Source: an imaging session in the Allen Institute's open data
# A small group of superficial interneurons marks the first sight of a picture

When a trained mouse was shown a new set of photographs, about thirty inhibitory neurons near the surface of its visual cortex went from near rest to intense, sustained activity. Within ten minutes most of that activity had gone. This could have been no more than the excitement of starting work, but chance supplied a test. The random sequence held back one of the eight pictures for more than seven minutes. When it finally appeared, the same cells ignited again, and a second, deeper group of inhibitory cells fell quiet. That picture never again had so abrupt an effect.

This is one session in one mouse, and the test is a single event. It suggests that newness is carried mainly by a small part of the inhibitory population, and that a few appearances of each picture wear it away.

## The circuit and the experiment

Other work divides cortical inhibitory neurons into a few families. Parvalbumin cells deliver fast inhibition near the cell bodies of excitatory neurons. Somatostatin cells inhibit their dendrites. Cells containing vasoactive intestinal peptide (VIP) are common in the upper layers and inhibit somatostatin cells, which inhibit them in return (see Millman et al., 2020, eLife). Layer 1 has further types of its own. In the task used here, VIP cells are driven by novel pictures. With familiar pictures they instead ramp up between presentations, especially when one is left out (Garrett et al., 2020, eLife). That comparison was between sessions. The present recording follows the first hour.

The mouse, a female of four and a half months, made the calcium indicator jGCaMP8s in inhibitory neurons of all families. Two-photon imaging followed 493 cells in primary visual cortex about eleven times a second, counting only once those seen in two planes. They lay in eight planes, 400 µm wide and 36 to 306 µm deep, spanning roughly layers 1 to 3. Their families are unknown, so every assignment below is a guess. Activity is given as the percentage rise in fluorescence over a cell's baseline (ΔF/F).

The mouse was head-fixed on a running disc. A picture flashed for a quarter of a second every three quarters of a second, and licking promptly when it changed earned water. The first five changes brought free water. The hour held 242 changes and 186 omitted flashes. An "appearance" below means one run of flashes of the same picture, typically about ten seconds long. Five minutes of grey screen came before and after the task, and a short film ended the session. By the protocol, this stage introduces eight pictures not used in training. The mouse's earlier history could not be checked.

## 1. New pictures ignite a small superficial group

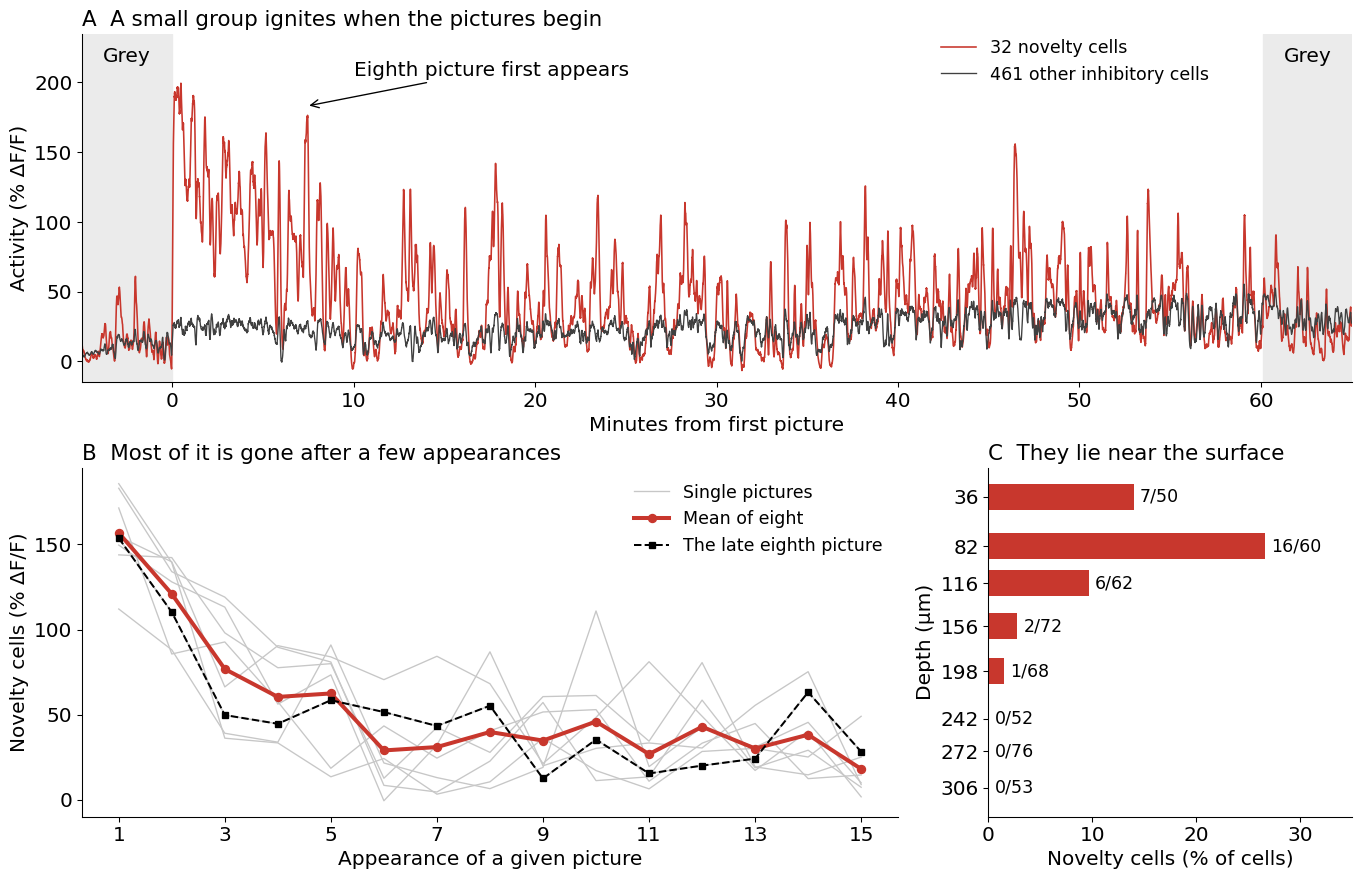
Thirty-two cells, 6% of the population, rose at the start of the task and later fell back, each time by more than one standard deviation of their own activity. I call them novelty cells. They averaged 14% ΔF/F on the grey screen, 181% over the first half minute of pictures, and 40% from the fifteenth minute on. The decline had a time constant of about four and a half minutes. The other 461 cells went from 11% to 27% and averaged 26% later.

Twenty-nine of the 32 lay in the top three planes, at 36 to 116 µm. They made up 27% of the cells at 82 µm, and none of the 181 cells at 242 µm or deeper. They are the extreme of a continuum: a criterion half as strict admits 68 cells, still mostly superficial.

Running does not explain them. The mouse ran faster during the grey screen than in the first minutes of the task, and the rise and fall were almost the same during running alone. Rewards were most frequent at the start, but the well-rewarded minutes 35 to 55 gave only 47%. Nor did the cells bleach or drift away. Their planes moved less than 1 µm, and late in the hour the group could still reach 160%. In raw fluorescence, their cell bodies brightened about five times as much as the surrounding tissue.

Their depth and their response to new pictures fit VIP cells, perhaps mixed with layer 1 interneurons. Both are recruited through nicotinic receptors when the cholinergic basal forebrain is strongly activated (Alitto and Dan, 2013, Frontiers in Systems Neuroscience). Visual input arriving together with such a modulatory signal is a plausible source of the sustained activity.

## 2. A latecomer restores the response

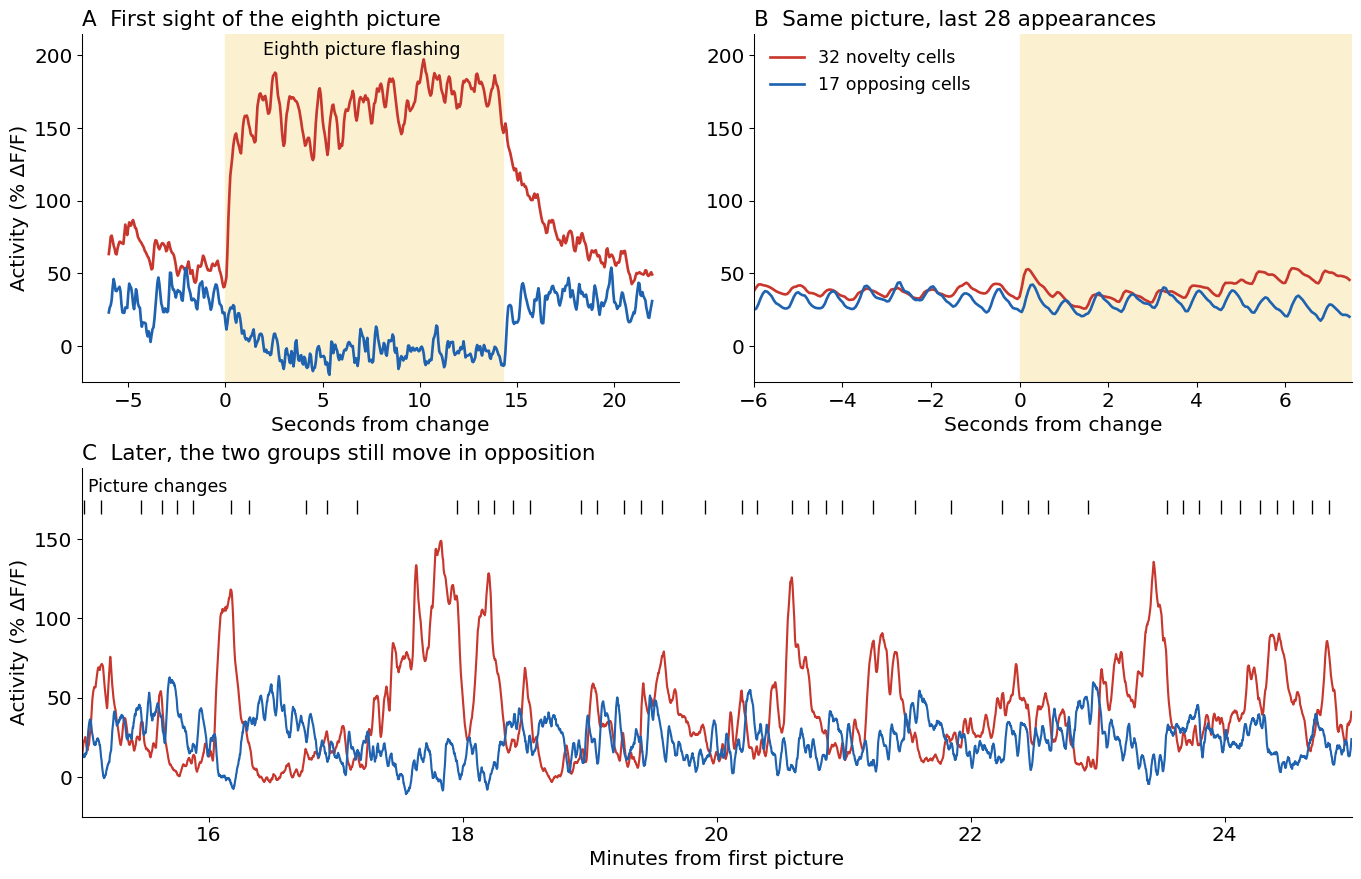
Seven pictures had appeared within the first 102 seconds. The eighth came at 7.3 minutes, outside the periods used to define the novelty cells. The group jumped from 54% to 154%, the largest step at any of the 242 changes, and 30 of its 32 cells rose. The very first flash evoked more than three times the group's usual response to a change. Activity stayed high for all 14 seconds that the picture kept flashing, and sank to 60% within about six seconds of its replacement. Cells at 198 µm and deeper rose on average by only 2 percentage points.

No reward had come for a minute, and the mouse did not lick for the first five seconds. It did slow down, but at 98 other changes with at least as much slowing the group's activity fell slightly on average. The picture was not simply a favourite of these cells either. Its second appearance gave 110%, but the group was already that active beforehand. Its third gave 50% over the first six seconds, in a slow climb from rest to about 100%. Neither began with a jump, and its last 28 appearances averaged 38%.

Across all eight pictures, the first four appearances gave 157%, 121%, 77% and 60%, and the late level was reached by the sixth. No picture faded appreciably during its first run of flashes; the loss showed when it returned.

The fading seems to belong to each picture separately, but the evidence has a weak point. Over the whole hour, the number of times a picture had appeared predicted the group's activity only a little better than elapsed time did (55% against 52% of the variance in held-out appearances), because the two mostly advance together. The latecomer is what separates them.

General fatigue of the cells cannot produce such a recovery. My guess is that the memory lies in their inputs, either in picture-specific synapses that weaken with use or in a recognition signal from elsewhere. A burst of arousal triggered by the unfamiliar picture would fit too, and no pupil measurement was available to test it.

## 3. A deeper group moves the opposite way

Most of the inhibitory cells rose and fell together. Seventeen did the reverse of the novelty cells during the last 45 minutes, with correlations below −0.2 after allowing for picture, running and licking. Time-shifted traces produced no such cells, and cells picked in one half of that period all kept their negative sign in the other. Fifteen of the 17 lay at 156 µm or deeper, as did two thirds of all cells.

These opposing cells were identified without reference to the late picture, yet its arrival took them from 36% to zero. They recovered as soon as it was replaced. On later appearances of the same picture they averaged 30%. The drop was present in the raw fluorescence of 16 of the 17, so it does not come from subtracting background light. It was not peculiar to newness: they also sank to about 10% when the novelty cells surged later in the hour. In the first minutes of the task they still answered individual flashes, from a lowered level.

Somatostatin cells under inhibition from VIP cells would behave this way. Somatostatin cells in layer 4 are also known to become more active as a stimulus grows familiar over days (Hayden et al., 2021, Journal of Neuroscience). If that identification is right, the first sight of a picture briefly lifts inhibition from excitatory dendrites, which could help the cortex learn it. The recording shows only the opposition. It cannot show a connection, and excitatory cells were not imaged.

## 4. The two groups exist before any picture is shown

On the opening grey screen, novelty cells already fluctuated together. With running accounted for, their mean pairwise correlation was 0.26, against 0.12 for random groups from the same depths. They also already moved against the opposing cells, with a correlation between the groups of −0.32 before the task and −0.48 after it.

The same held for the population at large. Pairs that fluctuated together on the opening grey screen tended to share fluctuations during the task (r = 0.50, against 0.05 with cell identities shuffled). Spontaneous coupling said little about whether two cells liked the same pictures (r = 0.09), and an hour of viewing did not improve that match (0.07).

"Novelty cell" is also too narrow a name. In the last 45 minutes the group surged above 100% on 33 occasions, typically for seven seconds. Picture changes seldom started these surges, but often ended them. Only two began within two seconds of a change, whereas about 40% ended within three seconds of one, twice the chance rate. From above 80% ΔF/F, the group fell within seconds to 40% after a rewarded change and 61% after an unrewarded one, against 81% if the picture kept repeating. Still, pictures, running, licking and slow trends together explained just a fifth of its variance in this period. The cells also leapt to 113% when the film began, although the mouse may have seen it before.

New pictures thus appear to seize a pattern that the circuit also produces by itself. My guess is that the unprompted surges reflect an internal state, such as alert waiting, that running speed reports poorly and that a reward ends.

## 5. The ramp during omitted flashes doubles within the hour

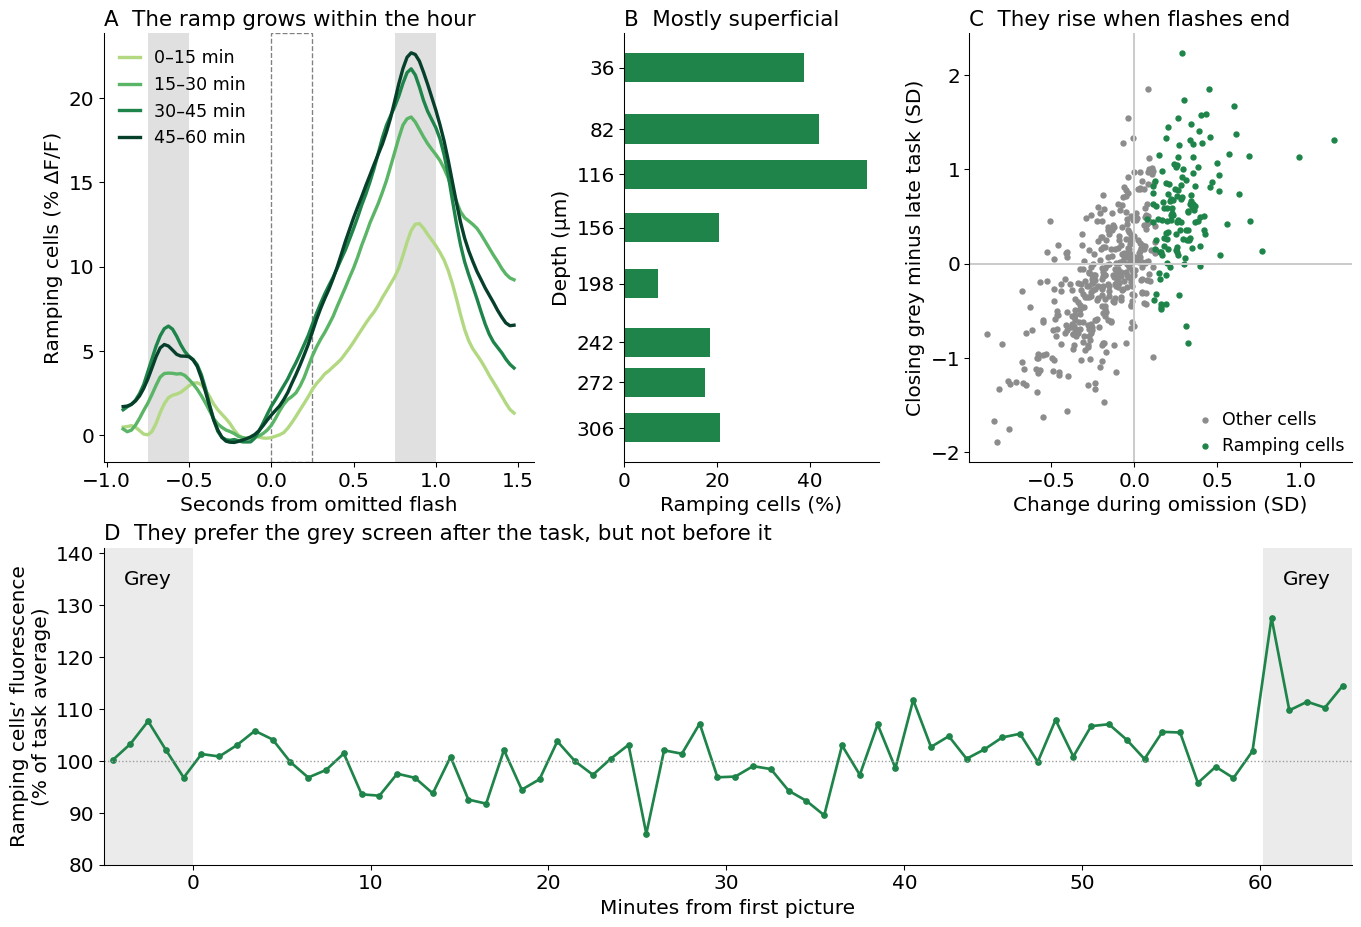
When a flash was left out (the dashed box, between two shaded flashes), 132 cells, or 27%, climbed steadily until the next picture arrived. Another 179 declined. Ramping cells made up 48% of the top three planes and 15% of the rest. Although they shared those planes with the novelty cells, they were largely different neurons: only eight of the 32 novelty cells ramped.

The ramp grew as the pictures aged. It measured 7%, 12%, 15% and 15% ΔF/F in successive quarters of the hour, and 115 of the 132 cells ramped more in the last quarter than in the first. The growth survived allowance for running speed, and the ramp occurred both in steady running and at rest. The same cells' responses to flashes also grew, but later and by less. So a pattern associated with well-learned pictures was strengthening within half an hour, although one session cannot separate familiarity from time on task.

The ramp need not signal a violated prediction. Across all cells, the change during an omission closely predicted the change between the end of the task and the long grey screen that followed (r = 0.75). Ramping cells rose from 39% to about 80% in the minute after the flashes ended. They were still at 65% in the fifth minute, when any expectation of the next flash should have lapsed. On the opening grey screen, however, they had been no more active than during the pictures.

The simplest reading is that these cells come to be held down after each picture and recover when the screen stays blank. An omission exposes the first second of that recovery. Electrical recordings in this task likewise show firing that ramps without interruption through the moment of the missing picture (Nitzan and Buzsáki, 2025, Science Advances). The cells' level during the flashes did not fall over the hour, so stronger inhibition alone is unlikely to explain the growth. They may also gain a steady drive that the pictures hold in check.

## 6. The response to a change goes with the mouse's stop

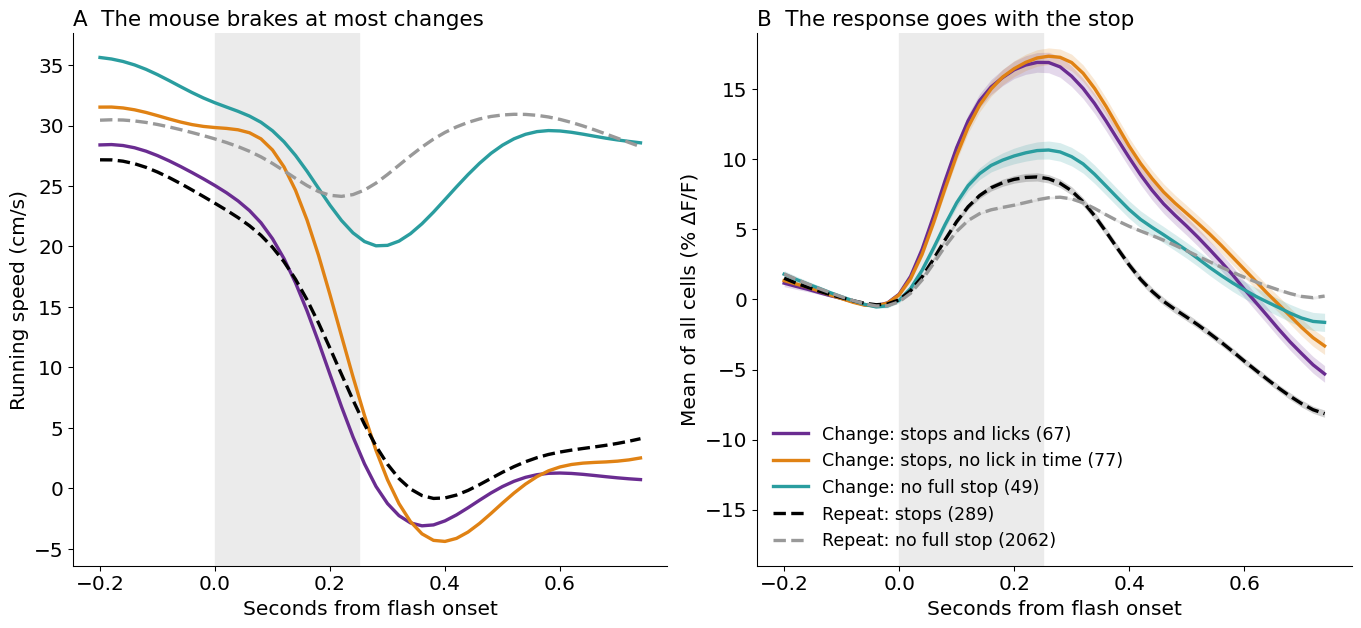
A changed picture evoked twice the population response of the same picture repeated, 12.5% against 6.1%. The response was reliably larger in 59% of cells and smaller in 16%. Unlike the novelty signal, this brief burst did not wear out: it was 12% in the first quarter of the hour and 14% in the last.

Judged by licking, the mouse did poorly, answering only 37% of changes in time. Its legs showed more. Of 193 changes that arrived while it was running, it stopped at 75%, against 12% of repeats. A stop here means losing three quarters of its speed in under half a second. Speed had halved by 0.2 seconds, whereas timely licks came at about 0.6 seconds. Many apparent misses were simply slow: of the 126 made while running, 46 were followed by a lick within a second and a half.

The inhibitory population responded equally when the mouse stopped and licked (14.8%) and when it stopped without licking in time (14.9%). It responded much less when the mouse ran on (9.3%). Most of this gap remained after allowing for the pictures involved, prior speed, recent licking and time in the session. It was opening by about a tenth of a second, as braking began. Braking itself, or brain movement caused by it, is an unlikely source, since equally hard stops at repeated pictures came with a response of only 7.5%.

A changed picture probably recruits excitatory inputs that have not adapted, and the interneurons pool them. The size of that volley may help decide whether the mouse brakes, with the lick settled later. In keeping with this, the flash after an omission also evoked a large response (10.6%) and stopped the mouse 48% of the time, although the picture had not changed. Fluctuating attention could equally be raising both the response and the chance of stopping.

## 7. Cells keep their timing better than their preferences

Ordinary repeated flashes raised activity in 88% of cells and lowered it in 6%. Among 357 cells with clear responses, the median time to half of the peak was 89 ms, and the middle 80% ranged from 54 to 174 ms. Cells at 198 µm and deeper led the more superficial ones by about 20 ms, although the topmost plane was also early. The opposing cells were late, at a median of 133 ms in the twelve that could be timed. These figures are averages over thousands of flashes and include the indicator's own delay.

The order was a property of the cells. It was nearly the same for two separate sets of four pictures (rank correlation 0.88) and for the two halves of the hour (0.83). Early cells are plausibly parvalbumin cells receiving direct feedforward drive. Late cells may depend on local input that builds during a flash, as somatostatin cells are thought to.

Picture preferences were broad and looser. Eighty percent of cells distinguished among the pictures, but 45% of all cells responded to all eight. A selective cell's profile across pictures correlated at 0.73 between separate samples from the same half hour, and at 0.64 between samples from different half hours. Its best picture matched in 47% and 37% of those comparisons, where chance is about 13%. Much of the apparent switching is therefore noise among near-equal responses, with a modest real drift on top. The population's code largely survived it: response patterns from the first quarter of the hour identified the picture on 66% of single flashes in the last, and patterns from the middle quarters on about 80%. Broad, fairly steady tuning is what would be expected of cells that pool many differently tuned excitatory neighbours.

## What the session suggests

Three kinds of unexpected event had different effects on this inhibitory population. A changed picture produced a brief, widespread burst that persisted all hour. A gap released a mostly superficial set of cells that, by the end, were more active on a blank screen. A new picture drove a small superficial group for many seconds and lowered the activity of a deeper one.

The last effect was concentrated in a few cells and a few minutes, so an average over all cells and the whole session would nearly erase it. Introducing new pictures one at a time through a session, with pupil size recorded and the cells' molecular types identified, would show whether it is the VIP–somatostatin switch that it resembles.

